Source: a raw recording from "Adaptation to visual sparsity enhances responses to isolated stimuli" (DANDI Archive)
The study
The authors image genetically targeted neurons of the motion-vision pathways in the optic lobe of living, head-fixed Drosophila by two-photon microscopy while the fly views light and dark patterns. They ask how these neurons adapt to stimulus sparsity, that is, whether contrast changes are rare and isolated or dense.

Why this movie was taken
It is one of many recordings covering several cell types of the ON (brightening) and OFF (darkening) pathways; it was not chosen for what it shows. Here Tm2 neurons (OFF-pathway medulla cells) of a 2-7-day-old female (R28D05-AD, R82F12-DBD, UAS-GCaMP6f) express GCaMP6f, brighter when calcium rises. One optical plane. Top: fluorescence, background subtracted. Bottom: difference from each pixel's median over the clip (grey none, white brighter, black dimmer). First minute (0-59.69 s) of a 15-min recording; 195 frames, each averaging 4 raw frames, about 0.31 s apart at the stated 13 frames/s (the file also carries a conflicting rate). Stimulus identity and times are not recorded; scale and orientation unknown. Large alignment jumps were undone in 43 raw frames; remaining whole-image jumps are not neural activity, paired black and white edges may be tissue motion, and faint stripes stray stimulus light. Bleaching is uncorrected.

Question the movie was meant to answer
Does calcium in Tm2 neurons change during visual stimulation, and if so when, where and in which direction?

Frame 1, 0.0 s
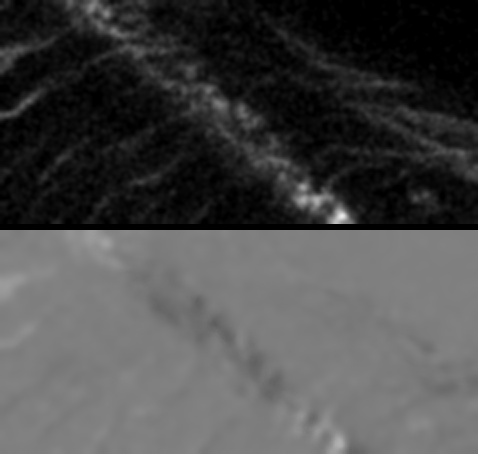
Tm2 neurons are columnar transmedullary cells, repeated across the medulla so that each samples one small patch of visual space. From other work, lamina neuron L2, which is driven by photoreceptors, is their main input. Tm2 depolarises when light dims and sends this OFF signal along its axon to the lobula, where cholinergic output helps T5 cells compute motion direction. GCaMP6f reports calcium entering the arbours, a slowed readout of mostly graded voltage. The study asks whether these responses depend on how rare or dense contrast changes are.

Here the neurons' arbours form a beaded, oblique layer, with thin neurites running roughly parallel on one side and converging on the other. Fibres on both sides suggest a medulla arbour layer joined by cell-body fibres and axons, but the plane does not prove it.

At the start the labelled arbours have visible baseline fluorescence. Relative to the clip median, the middle of the layer is dimmer while both ends, and some fibres beside one end, are brighter. The middle may hold less calcium than usual, but alternating light and dark edges toward one end suggest tissue offset. Bleaching alone would not make the middle start dim. One frame cannot establish a visual response.

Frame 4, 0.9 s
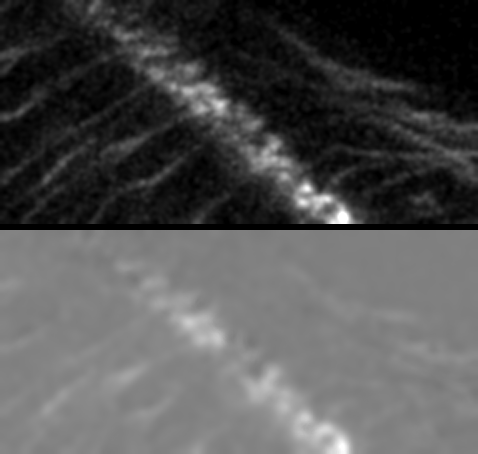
Calcium probably rises in Tm2 arbours across many neighbouring columns, since GCaMP6f fluorescence climbs along most of the layer. The arbours at the already bright end exceed their clip median by 0.3 s. Those in the middle, which began below theirs, catch up unevenly and are 30-65% above it by 0.9 s. The gain is mostly light without matching dark edges, and the fibres stay in register, so sideways tissue motion does not explain it.

L2 input could depolarise these cells together and open voltage-gated calcium channels if a broad part of their visual field darkened. However, two other Tm2 recordings of the same study also rise within the first 0.3-0.6 s, so the trigger is probably tied to the start of the recording, either the first state of the screen or the onset of laser scanning.

The neurites on the parallel-fibre side rise by a similar proportion, about 70%, as expected if calcium also enters axons, although a depth shift could add to it. The opposite end of the layer fades toward its median, so not every column takes part.

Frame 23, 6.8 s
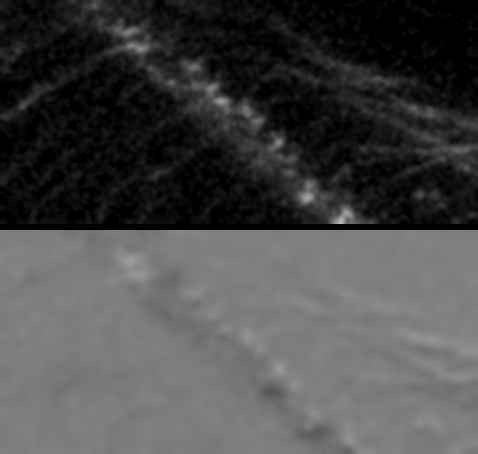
Tm2 calcium probably stays high for almost 4 s and then falls abruptly across many columns. Arbours and parallel neurites hold 40-70% above their clip median until 4.0 s and are close to it by 4.3 s. Bleaching would not act so abruptly. Two other Tm2 recordings of the same study also drop at 4.3 s, so this fall is probably locked to a shared change in the display or the recording. L2 drive would then weaken, letting Tm2 repolarise and clear calcium; GCaMP6f can report a fall this fast.

The signal does not settle afterwards. The columns at the converging-fibre end brighten once more at 4.6 s, much of the layer dips by 5.2 s, one group of neighbouring columns recovers at 5.8 s, and at 6.5 s most of the layer outside the converging-fibre end jumps 20-50% above median before falling back at 6.8 s.

The arbour pattern stays recognisable through these changes. By 6.8 s dark and light opposite edges of the layer show some sideways motion too, so the exact size of that last drop is uncertain.

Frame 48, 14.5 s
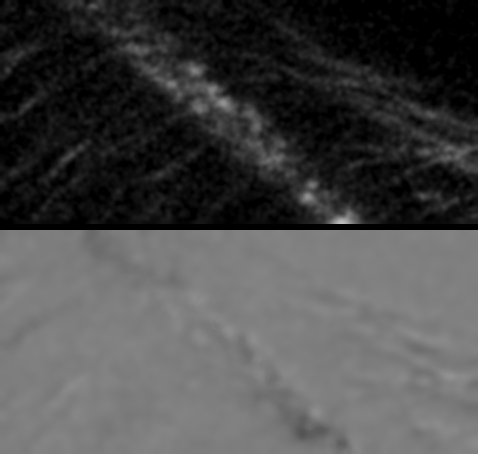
Tm2 calcium probably rises and falls together across much of the layer about every 2 s. Troughs 30-40% below the clip median come at 7.1, 8.9, 11.1 and 13.2 s, with recoveries near 8.6, 10.5 and 12.0-12.6 s. The far and middle arbours and the parallel neurites keep this rhythm together, whereas columns at the converging-fibre end follow it poorly.

Tissue movement explains it less well. The same arbours are recognisable and sharp in troughs and peaks, the image does not shift with a 2 s period, and the converging fibres dim only about half as much as the layer, so the whole picture is not simply dimmed. Movement does blur the layer at 9.2 s, but the trough is already there at 8.9 s in a sharp frame.

A broad light-dark alternation every 2 s could drive L2, and so these Tm2 cells, in step; bright phases are known to lower Tm2 calcium (PMC8371135). Without stimulus times this is a guess, and a rhythmic depth movement, for instance from the fly's own activity, is not excluded.

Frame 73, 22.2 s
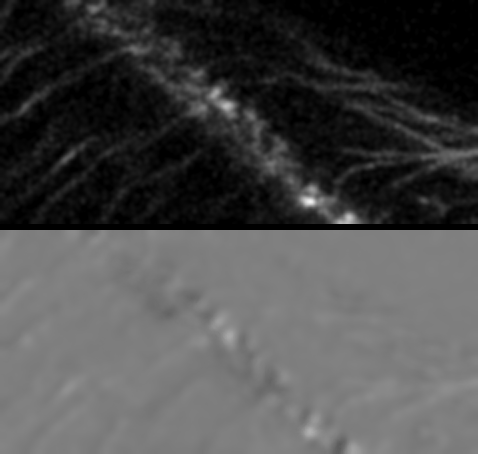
The layer-wide beat of Tm2 calcium probably continues for two more cycles and then stops. Movement displaces the layer at 15.1-15.7 s, so the low there is unreliable, but a broad rise at 16.6 s and a trough about 30% below median at 17.2 s keep the 2 s spacing. From 17.5 s the arbours stay within about 20-30% of their median with no clear rhythm, as if the drive that synchronised the columns had ended.

On top of the 16.6 s rise, two neighbouring arbour clusters at the converging-fibre end brighten more than the rest: one reaches about 65-80% above its median at 16.6-16.9 s and has lost most of this by 17.2 s. They have no matching dark edges. These columns may view a stronger local darkening, but this is a guess.

The light-dark pairs at 18.5 s look mostly like displacement. From 19.7 s the layer is steadier: a small mid-layer cluster stays modestly bright through 22.2 s, while columns beside it, away from the converging-fibre end, sit slightly low. The sharp neurites at 22.2 s probably reflect a well-aligned plane.

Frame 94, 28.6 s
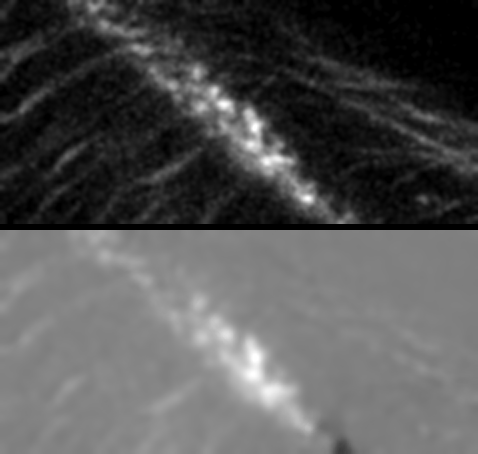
Calcium probably sweeps through Tm2 columns from the far end of the layer toward the converging-fibre end, after a lull. From 24.9 s the arbours drift to 20-40% below their clip median, apart from brief brightening at the converging-fibre end, partly during movement at 25.5-25.8 s. At 28.0 s the far-end arbours and the neurites joining them jump to more than twice their median while all other columns are still low. By 28.3 s the bright run reaches the middle, and by 28.6 s it lies from mid-layer almost to the converging-fibre end, as the far end fades.

The extreme converging-fibre end is still dim at 28.6 s because the sweep has not reached it. Beads keep their places as they brighten, and parallel neurites brighten in the same order, so displacement or refocusing explains this poorly. Columns just ahead of the bright front are at their lowest, about 50% below median.

If neighbouring columns view neighbouring patches of space, a moving dark edge could drive them in turn through L2, with a bright region or antagonistic surround lowering calcium ahead of it. This is a guess without stimulus times.

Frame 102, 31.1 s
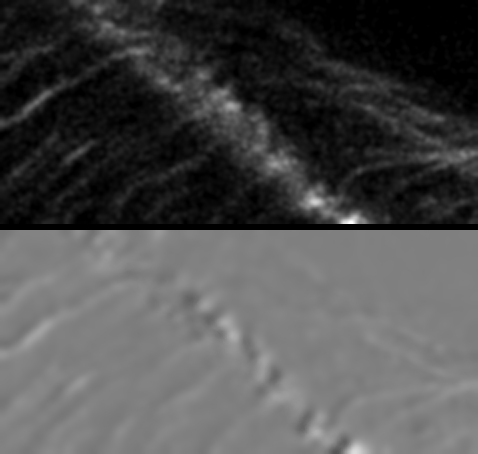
The sweep of Tm2 calcium reaches the converging-fibre end and is then cleared over about 2 s. Two neighbouring arbour clusters there flare at 28.9 s to nearly three times their median, completing a passage along the layer that took about 0.9 s from the far end. Their lateness is real: these arbours were recognisable but dim at 28.3 and 28.6 s.

The columns behind the front do not simply decay. Mid-layer arbours ease at 28.9 s, then rise again to about twice their median at 29.2 s along with the parallel neurites, and subside through 30.2 s. A second, weaker drive following the first could do this.

Much of the layer is still 30-50% above median at 30.5 s and lies close to it by 31.1 s, the far end slightly above. The curved branch is visible at both 28.9 and 31.1 s, so the plane is similar yet the arbours are much dimmer. Tm2 cells probably repolarise as L2 drive wanes, and pumps then remove calcium; GCaMP6f decay adds to the tail. The paired light and dark edges at 31.1 s mean mainly displacement.

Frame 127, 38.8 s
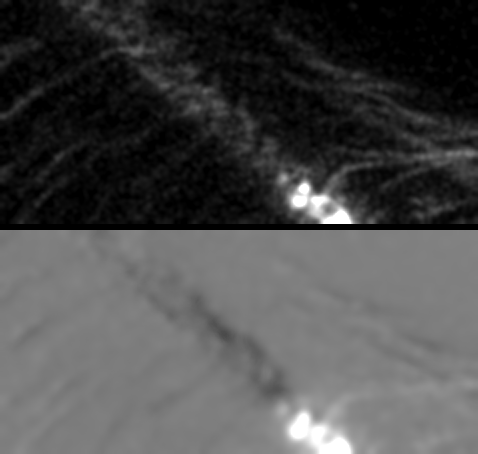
Calcium surges in a few neighbouring Tm2 columns at the converging-fibre end, after about 1 s in which calcium was low in every column. Earlier, mid-layer arbours are modestly bright from 32.0 to about 35 s and ease by 36.3 s. From 37.2 s the layer darkens, first toward the far end; by 37.8 s nearly all of it, including the converging-fibre end, is 20-50% below its clip median, and the parallel neurites are about 35% down. The end clusters then flare at 38.8 s to more than twice their median, about as strongly as at 28.9 s.

The lull is probably a real calcium fall, because the same arbours are recognisable throughout and it is too quick for bleaching. It precedes the flare, so the flare's own antagonistic surround cannot have started it. Tm2 calcium is known to fall when its patch of view brightens (PMC8371135), so a bright phase could produce it.

The arbours around a dark gap at the end stay in place as they flare. A dark edge entering these columns' part of visual space could drive them through L2. The curved branch beside them brightens too, perhaps as calcium enters an active cell's neurite.

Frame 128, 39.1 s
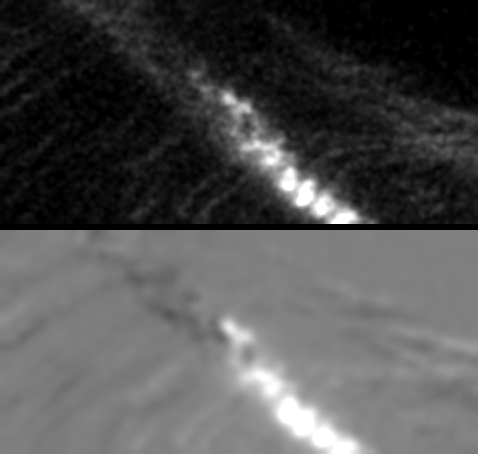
Calcium is now probably high in a longer run of neighbouring Tm2 columns, from the converging-fibre end to mid-layer. Within 0.3 s the arbours there go from about 40% below their clip median to well above it, while those toward the opposite end stay low. The end's evenly spaced bright clusters fit separate columns being driven together. If neighbouring columns view neighbouring patches of space, a dark edge sweeping across them could recruit them in turn through L2; this is a guess. The direction is opposite to the sweep at 28.0-28.9 s, which started at the far end.

The plane moves in this frame: the curved branch disappears, the long parallel neurite fades as others appear, and the converging fibres blur. The exact reach of the bright run at this instant is therefore uncertain. The start of the sequence is not, because at 38.8 s the mid-layer and far arbours were in plane, recognisable and dim while the end was already bright.

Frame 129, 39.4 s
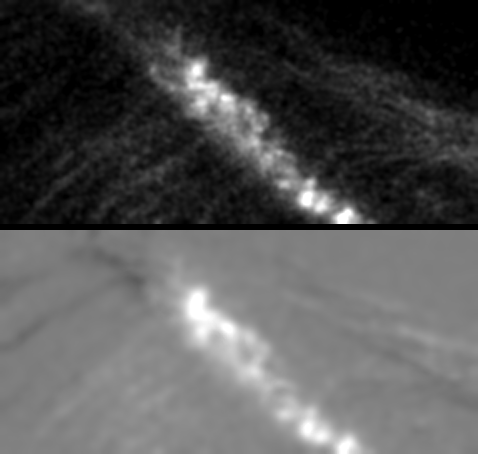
Calcium is probably rising in Tm2 columns successively farther from the converging-fibre end while beginning to fall at that end. Between 39.1 and 39.4 s, the arbours just beyond the previous bright run go from below their clip median to far above it. The brightest end clusters dim unevenly: one nearly disappears into the layer, while its neighbours stay clearly bright. Columns at the opposite extreme remain low.

With the 38.8 and 39.1 s frames, this makes three successive steps in one direction, which strengthens the idea of a dark edge crossing neighbouring columns' views and driving each through L2. Tm2 cells need not pass activity to one another to produce such a sequence.

The small dark gap in mid-layer stays recognisable, so sideways displacement alone is unlikely. However, the layer broadens, a side branch appears and the parallel neurites become more diffuse, so a tilting or shifting plane could exaggerate both the spread and the rapid fall.

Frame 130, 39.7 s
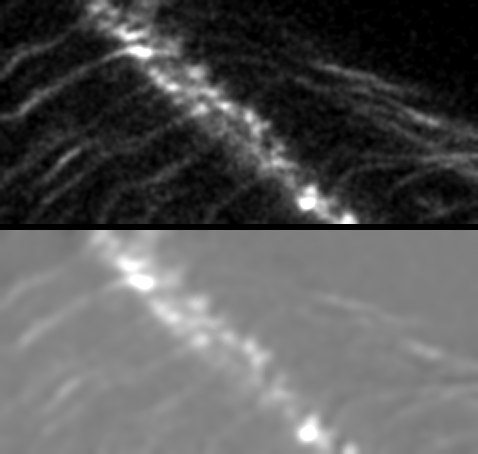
Calcium is now probably high in Tm2 columns out to the end farthest from the converging fibres, while it eases in columns that peaked earlier. That far end goes from below its clip median at 39.4 s to more than twice it, most strongly where the long parallel neurite joins the layer. The cluster that dominated at 39.4 s falls to a modest level, mid-layer arbours are on their way down, and one converging-end cluster remains very bright. The activity is thus a moving front with a trailing decay, as expected when columns are driven in turn and calcium is cleared, and GCaMP6f unbinds it, more slowly than the front travels.

This fourth step fits a dark edge reaching successive columns' views. The tissue also comes back into plane: neurites sharpen on both sides and the curved branch returns, so the size of the 39.4 to 39.7 s step is exaggerated. The order itself is well supported, because the far arbours were in plane and dim at 38.8 s and are in plane and bright now. The front has crossed the layer in about 1 s.

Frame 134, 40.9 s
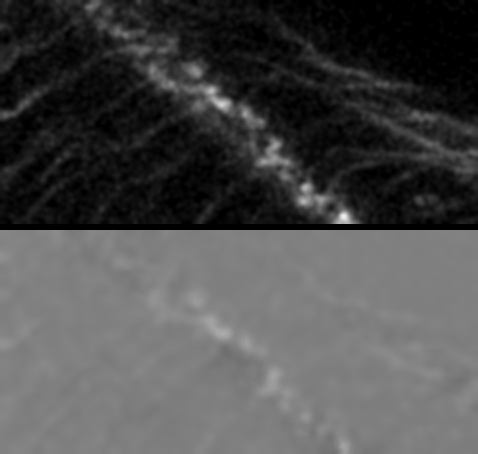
Calcium is probably being cleared across the Tm2 columns, ending the sweep in just over 1 s. The extreme far end is the last to peak: its arbours are brightest at 40.0 s, about 140% above their clip median, when the columns just behind have already lost more than half their gain. The far end then falls to about 60% at 40.3 s and is at its median by 40.9 s. Clusters at the converging-fibre end fade more gradually. As L2 drive wanes, these cells would repolarise, close voltage-gated channels and pump calcium out, with GCaMP6f adding a short tail.

The curved branch and many converging fibres stay recognisable throughout, so a large depth change explains the fall poorly. The parallel neurites fall on the same time course, which suggests that their calcium is cleared too.

Individual columns still differ: one rounded arbour between mid-layer and the far end nearly triples its median at 40.0 s and loses most of that by 40.6 s. By 40.9 s nearly all of the layer is close to its median.

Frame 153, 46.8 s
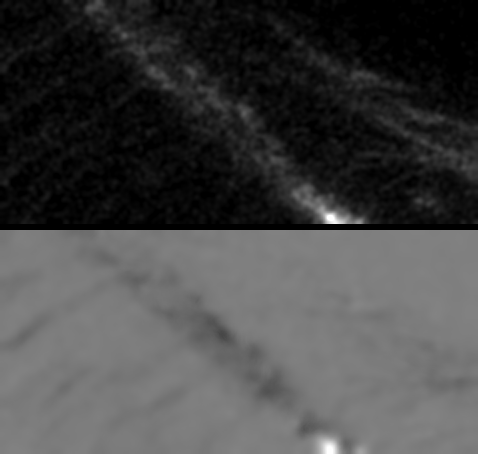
Calcium probably surges in one Tm2 column, or a very few, and later falls across the whole population. The rounded arbour between mid-layer and the far end starts to brighten at 42.5 s, reaches nearly three times its clip median at 42.8 s and loses most of its gain by 43.7 s. It stays in place without a matching dark edge, and most neighbours change little, so motion explains it poorly. A small dark feature in that column's view could drive it through L2, but this is a guess.

The other arbours drift down to about 20-30% below median by 45.8 s and then drop further: by 46.5 s those from mid-layer to the converging-fibre end are 40-55% below median, while the far end has dimmed only slightly. The same beads are recognisable at 46.2 and 46.5 s, so this is probably a real fall in calcium, as a bright phase moving into these columns' views could cause.

At 46.8 s the tissue partly leaves the plane: beads blur and many neurites vanish. The converging-fibre end nevertheless brightens, so its columns may be starting another rise.

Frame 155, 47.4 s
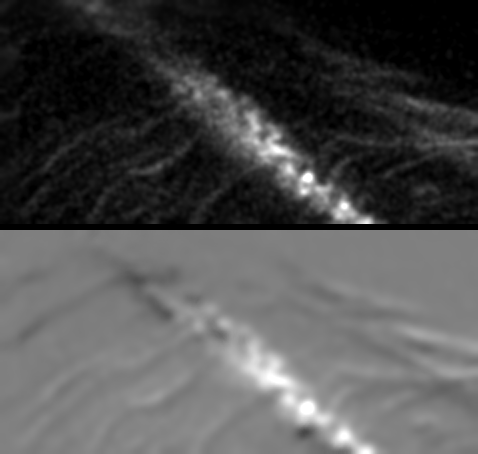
Calcium probably surges in Tm2 columns at the converging-fibre end and then rises toward mid-layer. By 47.1 s a run of neighbouring clusters at that end flares to more than twice its median, while mid-layer stays about 55% below its own. By 47.4 s arbours on the converging-fibre side of mid-layer are well above median and the extreme end, still raised, has lost more than half its gain. The far end remains low. The brightening at 46.8 s was therefore more likely the start of real activity than just a brighter arbour moving into view.

The order repeats that of 38.8 to 39.7 s, which supports a dark edge crossing neighbouring columns' views and driving each through L2.

A recurring tissue movement could exaggerate the order. The image is displaced at 47.1 and 47.4 s, and parallel neurites reappear only at 47.4 s, so the mid-layer rise is partly a returning plane. The end's fall within 0.3 s is steep even for GCaMP6f, and its broad clusters become small beads, so a depth shift probably adds to it.

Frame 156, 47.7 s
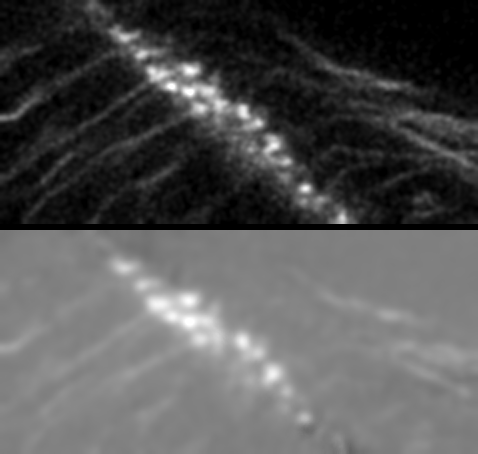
Calcium is now probably highest in Tm2 columns from mid-layer toward the far end, while it falls at the converging-fibre end. Within 0.3 s these arbours go from about 50% below their clip median to well over twice it, as a chain of discrete clusters. The outermost far columns are only slightly raised. The end clusters drop to median, although a bead pair there and the nearby curved branch stay recognisable, so that part of the decline is probably calcium being cleared.

The front has thus moved another step from the converging-fibre end, in the same order as 38.8 to 39.7 s. A dark edge again crossing successive columns' views and driving each through L2 would explain it, but that remains a guess.

The plane also shifts: long parallel neurites appear and the blurred far arbours sharpen, so the rise looks faster than it was. The neurites exceed their median by about 85% and the arbours by 120-180%, and the brightest neurites are those joining the newly active columns, so axonal calcium probably contributes and refocusing alone is an unlikely cause.

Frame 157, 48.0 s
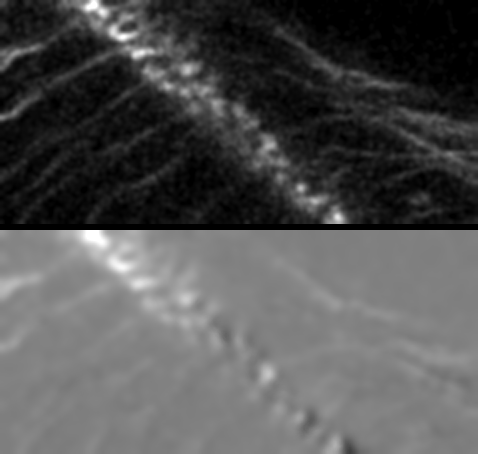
Calcium is probably now highest in the Tm2 columns at the extreme far end, while mid-layer columns are clearing theirs. The outermost arbours, only slightly above their clip median at 47.7 s, reach nearly three times it within 0.3 s, including a ring of signal around a dark gap. Mid-layer beads hold their positions but lose most of their excess, consistent with L2 drive ending, calcium being pumped out and GCaMP6f decaying.

This completes the passage from the converging-fibre end, which took about 1 s, as it did from 38.8 to 39.7 s. The repetition strengthens the guess of a dark edge crossing neighbouring columns' views.

The curved branch and converging fibres remain recognisable, so a wholesale depth change is unlikely. A neurite leading to the far end brightens as those nearer mid-layer fade. Neurites following the same order as the arbours they join fits calcium entering each active cell, though a slight tilt could exaggerate the contrast. At the converging-fibre end, paired light and dark edges mainly show displacement.

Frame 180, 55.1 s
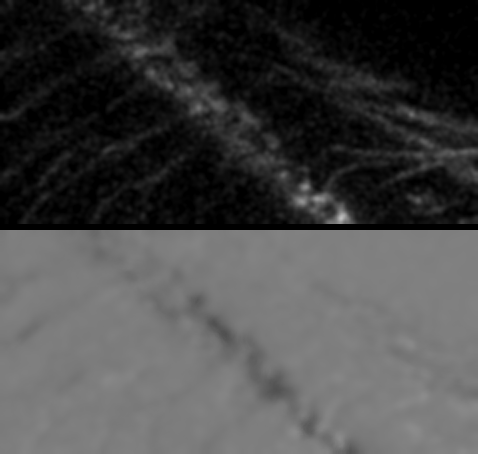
Calcium clears from the far-end Tm2 columns, most of it within about 0.6 s, and after a few seconds of mild excess the whole layer sinks into a lull. By 48.6 s the far end is only about 30% above its clip median, and at 49.2 s a couple of arbour clusters there are briefly raised again. The layer and the parallel neurites then stay 10-40% above median until about 52 s, far weaker than the surge, so this looks like residual or weak activity rather than a new sweep.

Arbours then drop below median, first on the far side of mid-layer at 53.5-53.8 s and across nearly the whole layer by 55.1 s, when most are 25-45% down. The curved branch is clear at both 51.7 and 55.1 s and the same arbours are recognisable, so a depth change explains this poorly. Tm2 cells may be repolarised, even hyperpolarised, by a brighter scene, which is known to lower their calcium (PMC8371135). Slow bleaching may contribute, but the similar lows near 27.7, 37.8 and 46.5 s were each followed by surges, so much of the dimming is probably reversible.

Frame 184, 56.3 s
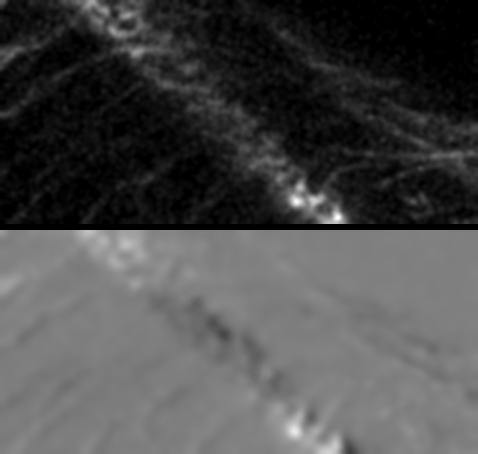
Calcium rises twice in separate places as the lull ends: first in Tm2 columns at the converging-fibre end, then at the far end, while mid-layer is still low. One end cluster brightens by 55.7 s, and by 56.0 s it and its neighbours are 50-90% above their clip median, with a weaker rise in the columns just beyond. By 56.3 s this has roughly halved, and far-end arbours stand about 50% above median. The same end beads and curved branch are visible at 55.1 and 56.3 s, yet the beads are clearly brighter, so a calcium rise there is convincing despite the blur at 55.7 s.

The far rise is not a continuation of the end flare, because mid-layer arbours between them are 30-50% below median and recognisable. It resembles 28.0 s, when the far end brightened alone over a dim layer, and could be the far columns meeting a dark edge first, with a separate local L2 drive at the other end.

The far neurites brighten along with their arbours, as calcium entry would produce, but the ring around a dark gap seen at 48.0 s reappears as other neurites fade, so a tilt may contribute. The rebound supports the lull being largely reversible rather than bleaching.

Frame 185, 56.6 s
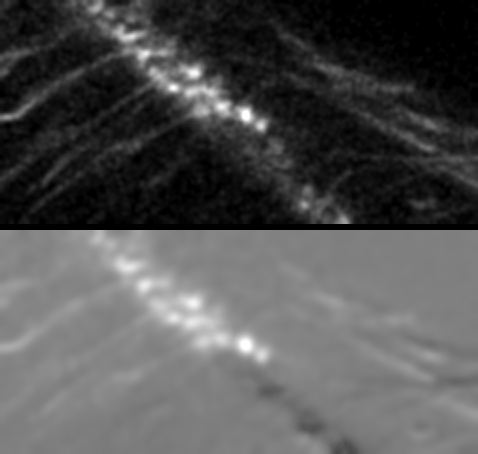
Calcium is sweeping through Tm2 columns from the far end into mid-layer, while it falls at the converging-fibre end. Within 0.3 s, arbours on the far side of mid-layer go from below their clip median to about twice it as a chain of discrete clusters, brightest in a neighbouring pair where the active run stops abruptly. The far end, which led at 56.3 s, is still rising. The end cluster keeps its bead pattern and the curved branch is still visible, yet the beads drop to about 20% below median, as expected if L2 drive wanes and calcium is pumped out.

The front travels away from the far end, in the direction of the 28.0 to 28.9 s sweep and opposite to those at 38.8 and 47.1 s. A dark edge moving that way across successive columns' views would explain it, but this remains a guess; the earlier end flare needs a separate drive.

Long parallel neurites on the active side brighten in step with their arbours, probably with axonal calcium. They and the converging fibres also sharpen and the far ring disappears, so a plane shift probably exaggerates the surge rather than creating it.

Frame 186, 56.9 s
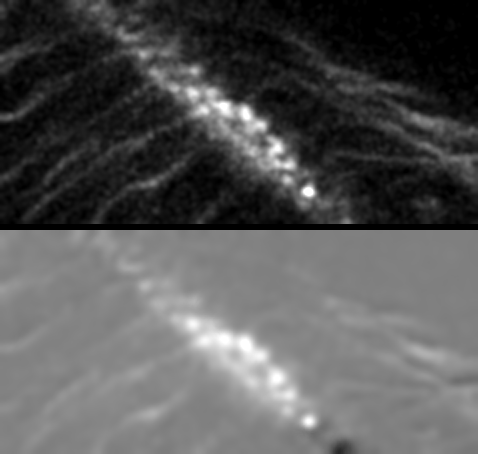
The sweep of Tm2 calcium has moved on from mid-layer almost to the converging-fibre end, while calcium falls toward the far end. Within 0.3 s the arbours beyond the bright mid-layer pair go from at or below their clip median to about twice it or more, as a run of discrete clusters ending in one intense bead. The pair itself stays bright in place, so sideways displacement is a poor explanation. Only the extreme converging-fibre end remains low.

The order since 56.3 s is far end, mid-layer, then the converging-fibre side, the same as at 28.0 to 28.9 s and the reverse of 38.8 to 39.7 s and 47.1 to 48.0 s. A dark edge moving in that direction across neighbouring columns' views could drive each through L2; this is a guess.

A small tilt is also likely, since a parallel neurite appears beside the newly bright columns as the curved branch fades. The arbours just ahead of the front were blurred at 56.6 s, so its sharp edge there may have been partly focus, but the extreme end was in plane and dim then, so it had not yet been reached.

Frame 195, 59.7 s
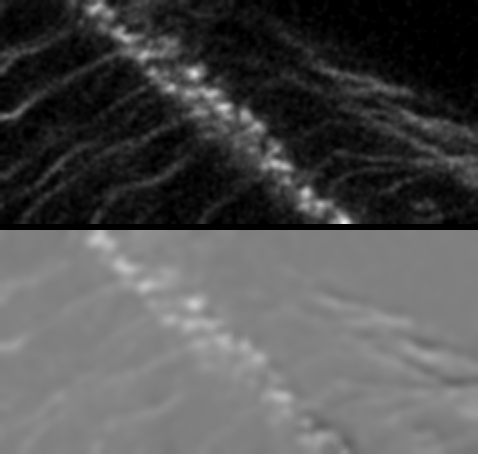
Calcium surges in Tm2 columns at the converging-fibre end, completing the sweep, and is then cleared over about 1 to 2 s, leaving the layer only mildly above its clip median. By 57.2 s several end clusters reach nearly three times their median while mid-layer arbours lose much of their excess. From 56.3 s, activity has therefore moved from the far end through mid-layer to this end in about 0.9 s. That is the direction of the 28.0-28.9 s sweep and the reverse of those at 38.8 and 47.1 s, so dark edges moving both ways across the columns' views could explain all four; the end flare at 56.0 s was separate.

The curved branch, faint at 56.9 s, returns at 57.2 s, so refocusing probably exaggerates that step. It then stays visible while the same end beads dim, mostly by 58.5 s, so the fall more likely reflects Tm2 repolarisation, calcium removal and GCaMP6f decay.

The rounded arbour between mid-layer and the far end, placed like the one at 42.8 s, is 50-90% above its median from 58.8 s. The layer ends 20-45% above its median, well above its 55.1 s low, which argues against bleaching as that lull's main cause.

